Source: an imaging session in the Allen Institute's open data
# The first hour of new images: VIP cells surge near the cortical surface, then begin to fill the gaps

When this mouse was shown eight photographs it had never seen, the VIP interneurons nearest the surface of its visual cortex responded enormously for about two minutes. The typical image-driven cell there responded nearly five times as strongly as in the minutes that followed. VIP cells 150 to 200 µm further down, under the same patch of cortex, reacted far less. Over the rest of the hour the responses to images shrank at every depth, and activity began to grow in the pauses when an expected image failed to appear.

That late pattern is a step towards the one VIP cells are known to show for long-familiar images. Familiarity is only one possible cause here, since the animal also stopped working for reward after a quarter of an hour.

## The cells and the experiment

VIP cells are inhibitory neurons named for the vasoactive intestinal peptide they make. They inhibit somatostatin cells, which inhibit both the excitatory pyramidal cells and the VIP cells themselves. Active VIP cells can therefore release a patch of cortex from inhibition. Earlier work shows that they are more active during running (Pakan et al., 2016, PMC5030095). It also shows that novel images drive them, whereas familiar images suppress them and leave them ramping up between presentations (Garrett et al., 2020, PMC7043888).

The mouse, an adult male, was head-fixed on a running disc. An image flashed for 250 ms every 750 ms, and licking when the image changed earned water. About one flash in 25 was omitted. The animal knew the task and had met omissions in three earlier sessions, so only the pictures were new. Five minutes of grey screen came before and after the hour-long task, and a short repeated film ended the session.

In the first 11 minutes the mouse caught 28 of 34 changes, though it also licked too early on 83 trials. It caught 2 of 24 in the next five, and none of the remaining 257. It did not doze off. It ran more, and its pupil widened.

Two-photon imaging of the calcium indicator GCaMP6f followed 69 VIP cell bodies, about 11 times a second. Of these, 59 lay in primary visual cortex (V1), at depths of 75, 150, 221 and 276 µm. Ten lay at 298 µm in the neighbouring lateromedial area (LM). Responses are given as the percentage rise in a cell's fluorescence, after removing the glow of the surrounding VIP fibres. As expected for new images, the flashes excited most cells, 55 of the 69. Their signals began to rise about 90 ms after image onset and peaked near 300 ms.

## 1. The opening surge is largest near the surface

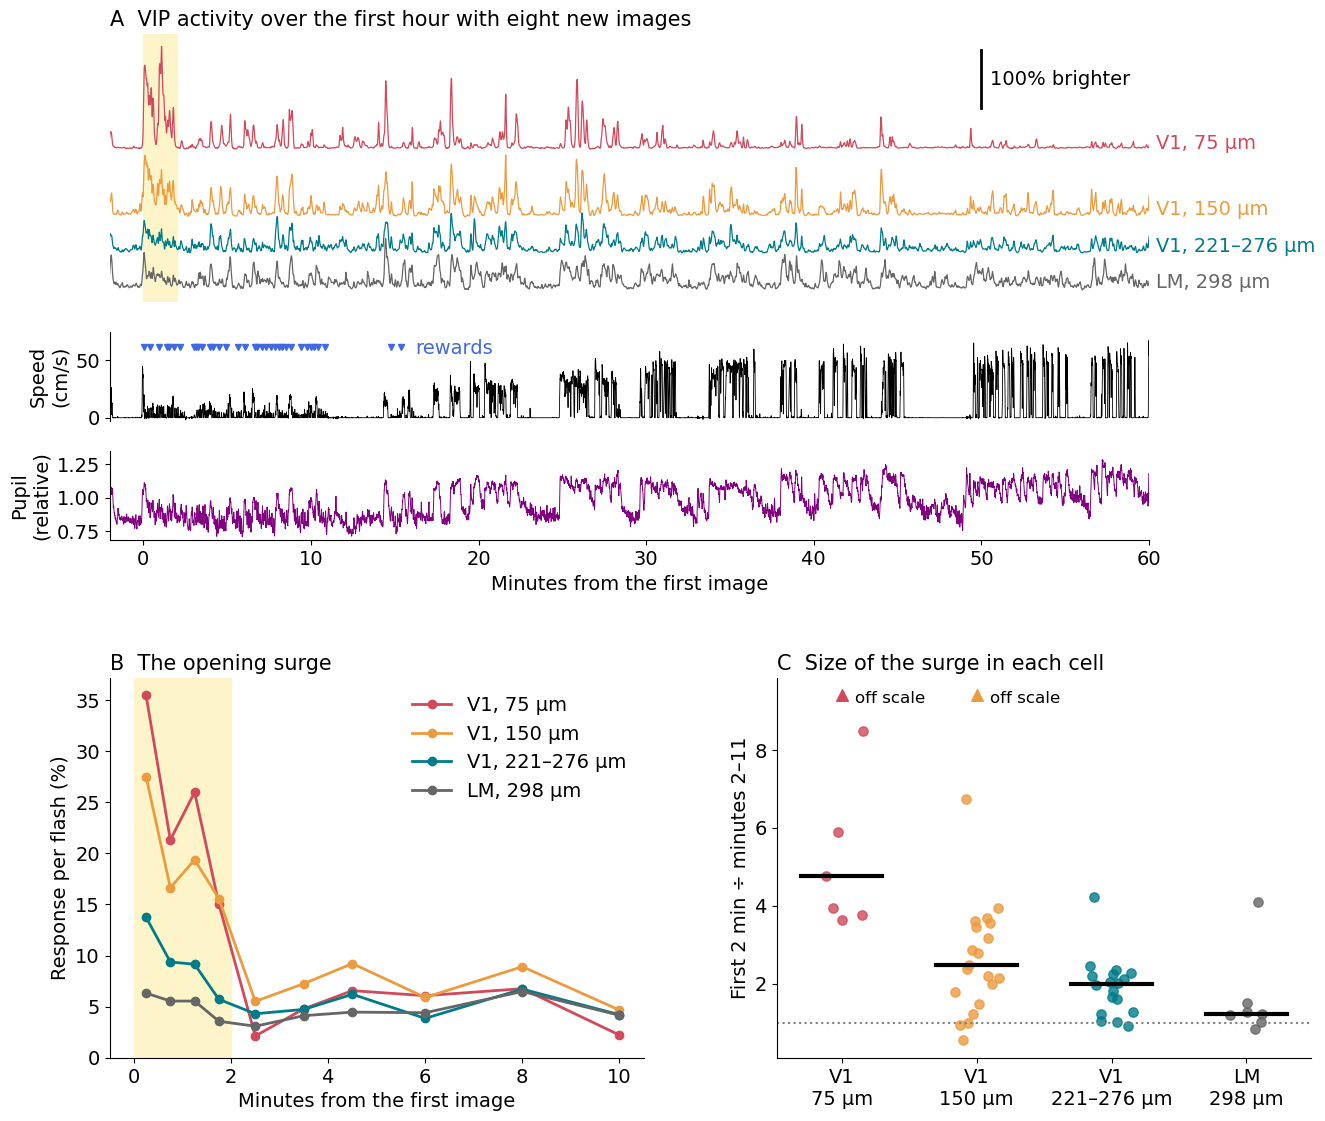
*Mean activity of cells that images drove in the first 11 minutes, with behaviour. Yellow marks the first two minutes. Loss of focus adds to the late fading in A. In C, dots are cells and bars are medians.*

During the first two minutes, cells at 75 µm responded to each flash a median 4.7 times as strongly as they did over the next nine minutes. The factor was 2.5 at 150 µm, 2.0 in deeper V1 and 1.2 in LM (7, 21, 18 and 7 cells). All seven superficial cells exceeded threefold, against one of the 18 in deeper V1. The other four cells at 75 µm showed no surge. Once it had passed, all four groups settled to similar responses of about 5 to 7% per flash.

The particular images shown early, and the animal's movements, explain part of this, and nearly all of it in the deeper cells. With both matched, the factors fell to 3.7, 1.8, 1.2 and 0.9. The superficial cells dimmed by less than a tenth over these minutes, so they had not yet slipped out of focus. The surrounding fibres showed the same trend with depth. The task opened during a sprint, and the pupil was 6% wider in the surge than afterwards, but matching pupil size too still left a factor of 3.2 at 75 µm.

Nor do superficial cells merely exaggerate whatever the deeper ones do. On flashes that drove the deeper cells about equally, the 75 µm cells gave 19% in the first two minutes and 7% in the following nine.

Both the newness of each picture and the start of the task may contribute. For all eight images, the superficial cells responded more on the first appearance than on the average of the next four. The advantage was 4.1-fold for the five images introduced in the first 92 seconds, and 2.5-fold for the three introduced after three minutes. Those first 92 seconds also held five free rewards. The superficial cells could still burst briefly later on, until most drifted out of focus in the second half hour.

Cells at 75 µm sit in or at the border of layer 1, where feedback from other cortical areas and many neuromodulatory axons arrive. My guess is that a short-lived input there amplifies their visual drive when the scene is unfamiliar. If so, the release from inhibition at a first encounter would be led by the most superficial VIP cells.

## 2. Activity moves from the images into the gaps

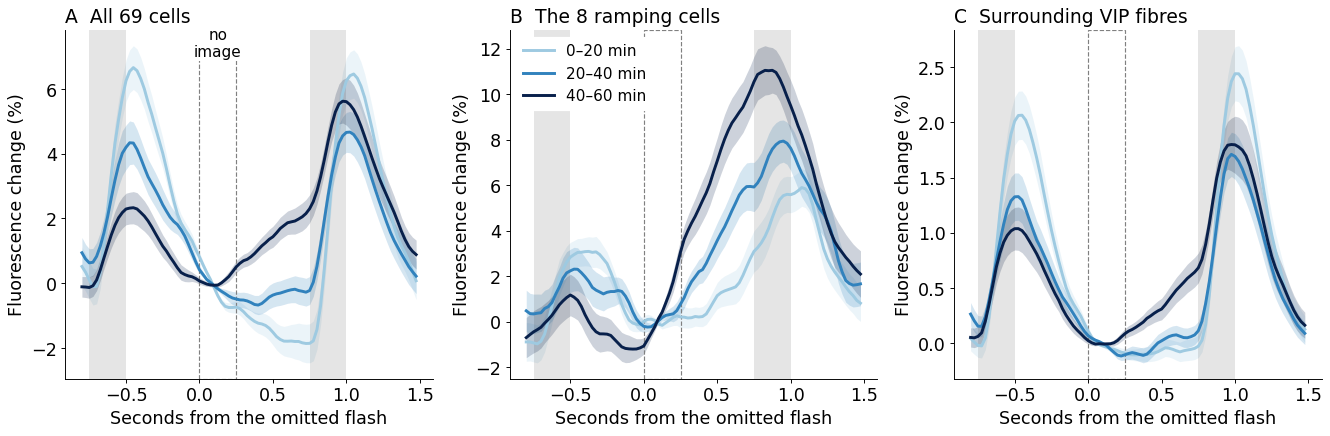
*Activity around omitted flashes in each third of the hour. Grey bars are images, dashes mark the missing one, and shading is the standard error.*

After the surge came a slower decline. For the same images and running state, responses in the last 20 minutes were 49% of those in minutes 11 to 31 (95% interval 41 to 61%). The focal plane drifted, and by the end the surging cells at 75 µm kept a median of only 14% of their brightness above background. Drift contributes to the decline: cells that were growing brighter kept 78% of their response, and those growing dimmer kept 39%. But 20 cells of steady brightness kept 54%. The mesh of fibres, which should be less sensitive to focus, kept 51 to 58% in the four deeper planes and only about a fifth at 75 µm.

Activity during the 189 omissions went the other way. In the first 20 minutes the population's fluorescence simply decayed through the gap, by 1.7%. In the last 20 it climbed by 1.9%. One cell ramped significantly in the first third of the hour, and ten did in the last.

Eight cells, spread over both areas and from 75 to 298 µm, ramped reliably across the session as a whole. Their ramp grew from 2.0 to 5.3 to 9.1% over the three thirds. It grew in all eight, including four that were dimming, and it grew when the mouse stood still. About half of them were not image-driven, so activity partly passed to different cells. Across all cells, the chance of a calcium event in the gap doubled from 3.7 to 7.5%, while the chance of one after a flash fell from 8.0 to 5.5%.

Some of the growth is unmasking, because a smaller image response leaves less fading fluorescence to hide a ramp. Yet after quiet flashes alone, the population ramp still rose from 0.7 to 2.4%. Arousal is harder to exclude, since the pupil widened along with time. Allowing for pupil, running and the preceding activity cut the correlation with time from 0.45 to 0.18 in the eight ramping cells, and removed it from the all-cell average.

The conversion was also incomplete, as images still excited the population at the end. The cells look like an early stage of the novel-to-familiar switch that Garrett and colleagues found between sessions, though this recording cannot separate familiarity from disengagement or the passage of time.

The ramp need not be a prediction. Electrical recordings in this task suggest that cortical ramps continue the recovery from the previous image, with no separate response to the omission (Nitzan and Buzsáki, 2025, PMC12094227). A plausible mechanism is that repeated images recruit more somatostatin inhibition, from which VIP cells escape when the screen stays grey.

## 3. Image preferences outlast the decline

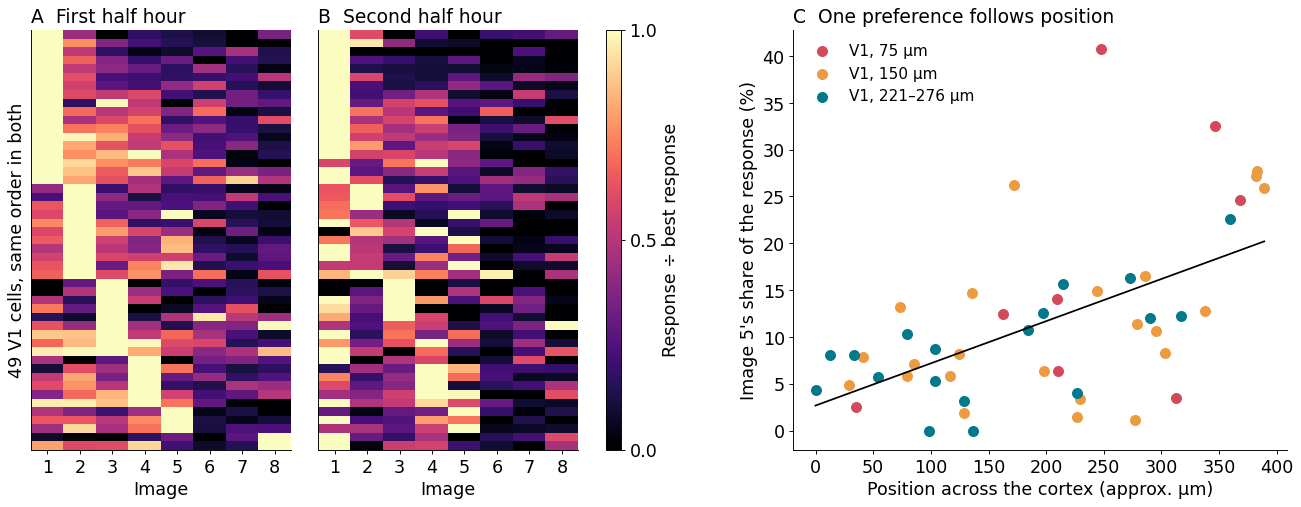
*Images are numbered from most to least effective in V1. In A and B each row is one cell, scaled to its best response in that half hour.*

A pure novelty alarm would treat eight equally new pictures alike. These cells did not. Fifty of the 55 image-driven cells distinguished among them. The best image drove V1 more than five times as strongly as the worst, 6.5% against 1.2%, and it was the favourite of 21 of the 49 image-driven V1 cells. Tuning was broad, with a median sparseness of 0.37 on a scale where 0 means equal responses to all images and 1 means a response to only one.

Each cell nonetheless had its own profile and kept it. A V1 cell's responses to the eight images correlated at a median 0.87 between the two half hours, against 0.35 when compared with another cell's. Thirty-two of the 49 kept the same favourite. Profiles also largely survived the switch between stillness and running (0.75). Time and state mostly changed how strongly a cell responded, and left its preferences in place.

One preference was laid out across the cortex. Image 5 accounted for 7% of a cell's summed response on one side of the field and 17% on the other, roughly 260 µm away. The correlation with position was 0.56 (p about 0.001 against shuffled positions, allowing for eight images). The gradient pointed in much the same direction at 75, 150 and 221 µm and in both half hours. The surrounding fibres showed it more clearly still (0.80), but it persisted in the cell bodies when twice their glow was removed. No other image had a significant gradient across cells.

The likely cause is V1's map of visual space. If VIP cells pool the excitatory cells around them, they will inherit a preference for whichever picture has effective features at that spot. Receptive fields were not measured, so this is an inference. It would mean that new images relieve inhibition unevenly, according to what they contain and where.

## 4. The cells signal changes that the mouse ignores

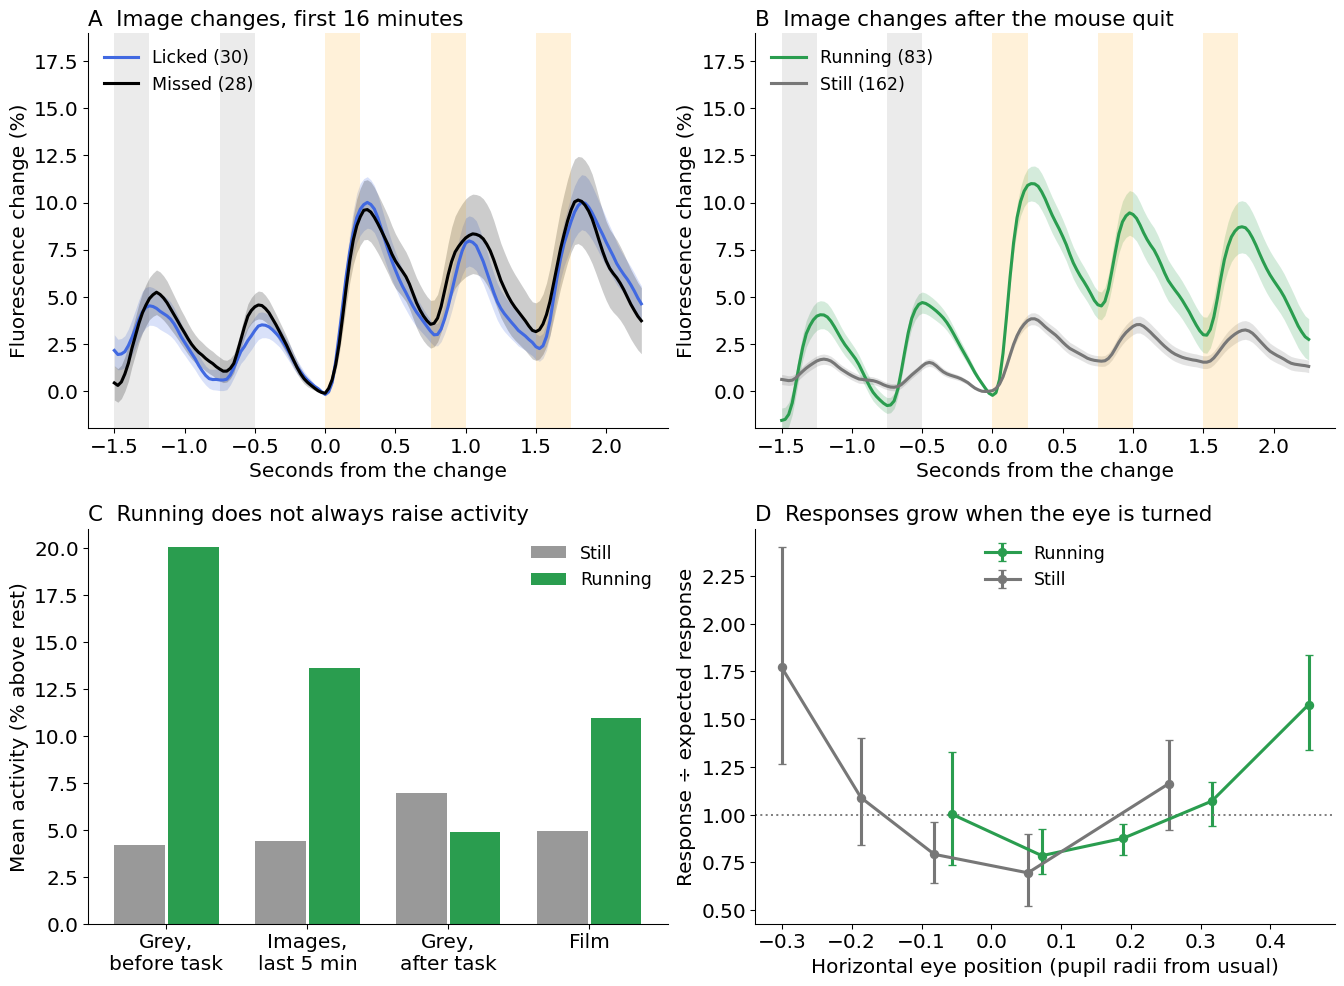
*A and B: mean response of all cells to a change, with the new image in orange and trial counts in brackets. C: activity in four periods. D: flash responses relative to those expected for the same image, state and time, with 95% intervals.*

The first flash of a changed image evoked 2.6 times the response of a much-repeated one (1.8 times in detected calcium events), and 53 of the 55 image-driven cells favoured it. Most of the advantage was gone one flash later: the population gave 6.6% to the change, 2.9% to the first repeat and 2.6% to later repeats.

This signal did not detectably depend on the animal's report. In the first 16 minutes, 30 changes that drew a lick evoked 9.4 ± 1.3%, and 28 missed changes evoked 9.0 ± 1.5%. Most of those misses came just as the mouse was giving up. The ratio of change to repeat was 2.8 while it worked and 2.6 after it had quit.

The simplest mechanism is adaptation of image-specific excitatory inputs, which a different picture bypasses. The mouse's failure to respond probably arose beyond these cells, for instance in a loss of motivation.

## 5. Running multiplies visual responses, but is not always enough by itself

For the same image and part of the session, running enlarged the flash response 3.8-fold (interval 3.0 to 4.5). The gain was four to five in V1 and 1.8 in the small LM sample. Most of it was present at low speeds. In the later part of the session the response was 1.2% at rest, 4.1% at 3 to 10 cm/s (mostly as sprints began or ended), 5.2% at 20 to 40 cm/s and 3.6% above that. Sideways movement of the brain did not account for it.

The surprise came on the grey screen. Before the task, about half a minute of running raised mean activity from 4% to 20%, the textbook result. In the last five minutes of images, running still raised it from 4% to 14%. Then the images stopped, and so did the effect. Over 14 bouts averaging 47 cm/s, activity was 4.9% during running and 7.0% at rest, although the pupil dilated by 12%. Forty-seven of the 69 cells were less active during running, and calcium events fell from 6.1 to 3.3 per cell per minute. Only four cells kept a large running response. During the film, running at the same speed raised activity again, from 5% to 11%, though mostly in a quarter of the bouts.

The small reversal could reflect the brain shifting with posture. The missing increase is hard to explain that way, or by drift, because the increase was present just before and just after. It differs from the finding of Pakan and colleagues that running activates VIP cells with or without a pattern on the screen.

Running is thought to reach VIP cells partly through acetylcholine. One guess is that the early, occasional runs came with a burst of alertness that could fire the cells unaided. The later, habitual sprints may have supplied only enough drive to amplify a visual input. The early runs were also slower, about 24 cm/s, so speed cannot be excluded.

## 6. Eye position says more than pupil size

Pupil size had a modest and inconsistent link to the responses. In the still mouse, wide pupils went with responses 1.7 to 2 times those at narrow pupils after minute 27, but not earlier.

Eye position mattered more. On the tenth of running flashes when the eye was turned furthest in one direction, responses were 1.6 times the expected size. On the tenth of still flashes when it was turned furthest the other way, they were 1.8 times. Pupil size and speed were nearly unchanged at those moments.

Part of this follows the eye's movement. In the still mouse, responses were twice the expected size within two seconds of a rapid eye movement, and 0.7 times after 15 seconds without one.

Image identity, change, running, time, pupil and eye position together predicted 44% of the flash-to-flash variance of the population in held-out stretches of the session. Leaving out eye position cost six percentage points, and leaving out the pupil cost one.

The boost appeared for seven of eight images in one direction and for all eight in the other. A turned eye may mark a moment of active looking that the pupil does not reveal. Equally, the cause may be visual: shifting any picture on the retina would recruit unadapted inputs, much as an image change does.

## 7. The cells respond rarely, and together

Averages suggest that the population answers every flash. In fact the median cell produced about five detectable calcium events a minute, and the median image-driven cell had one on only 6% of flashes. Weak firing escapes detection, so these are lower bounds.

Half of all flashes recruited two cells or fewer. But 3.7% recruited at least a third of the population, against 0.8% expected if cells were independent given the image, running state and quarter of the hour. A quarter of these fell in the opening surge, and the excess held without it. After one such flash, the next was equally crowded 47% of the time. The shared fluctuation died away over about six seconds.

Single pairs of V1 cells were only weakly correlated from flash to flash (median 0.10). The group averages were closely linked between 75 and 150 µm (0.67) and less so between V1 and LM (0.32). A shared modulatory input could produce such episodes. So could the mutual inhibition between VIP and somatostatin cells (Millman et al., 2020, PMC7591255), which would let a small advantage tip the whole local group into activity.

## What one session can say

These measurements come from one mouse, with one field of view per depth. Somatostatin cells, pyramidal cells and neuromodulators were not recorded, so every mechanism above is borrowed from other work or guessed. The stable preferences, the change response and the running gain rest on hundreds or thousands of flashes. The opening surge and the failure of running on the grey screen each happened once. The surge offers the clearest test: if it reflects novelty, it should be absent from superficial VIP cells when a session opens with familiar images and the same free rewards.

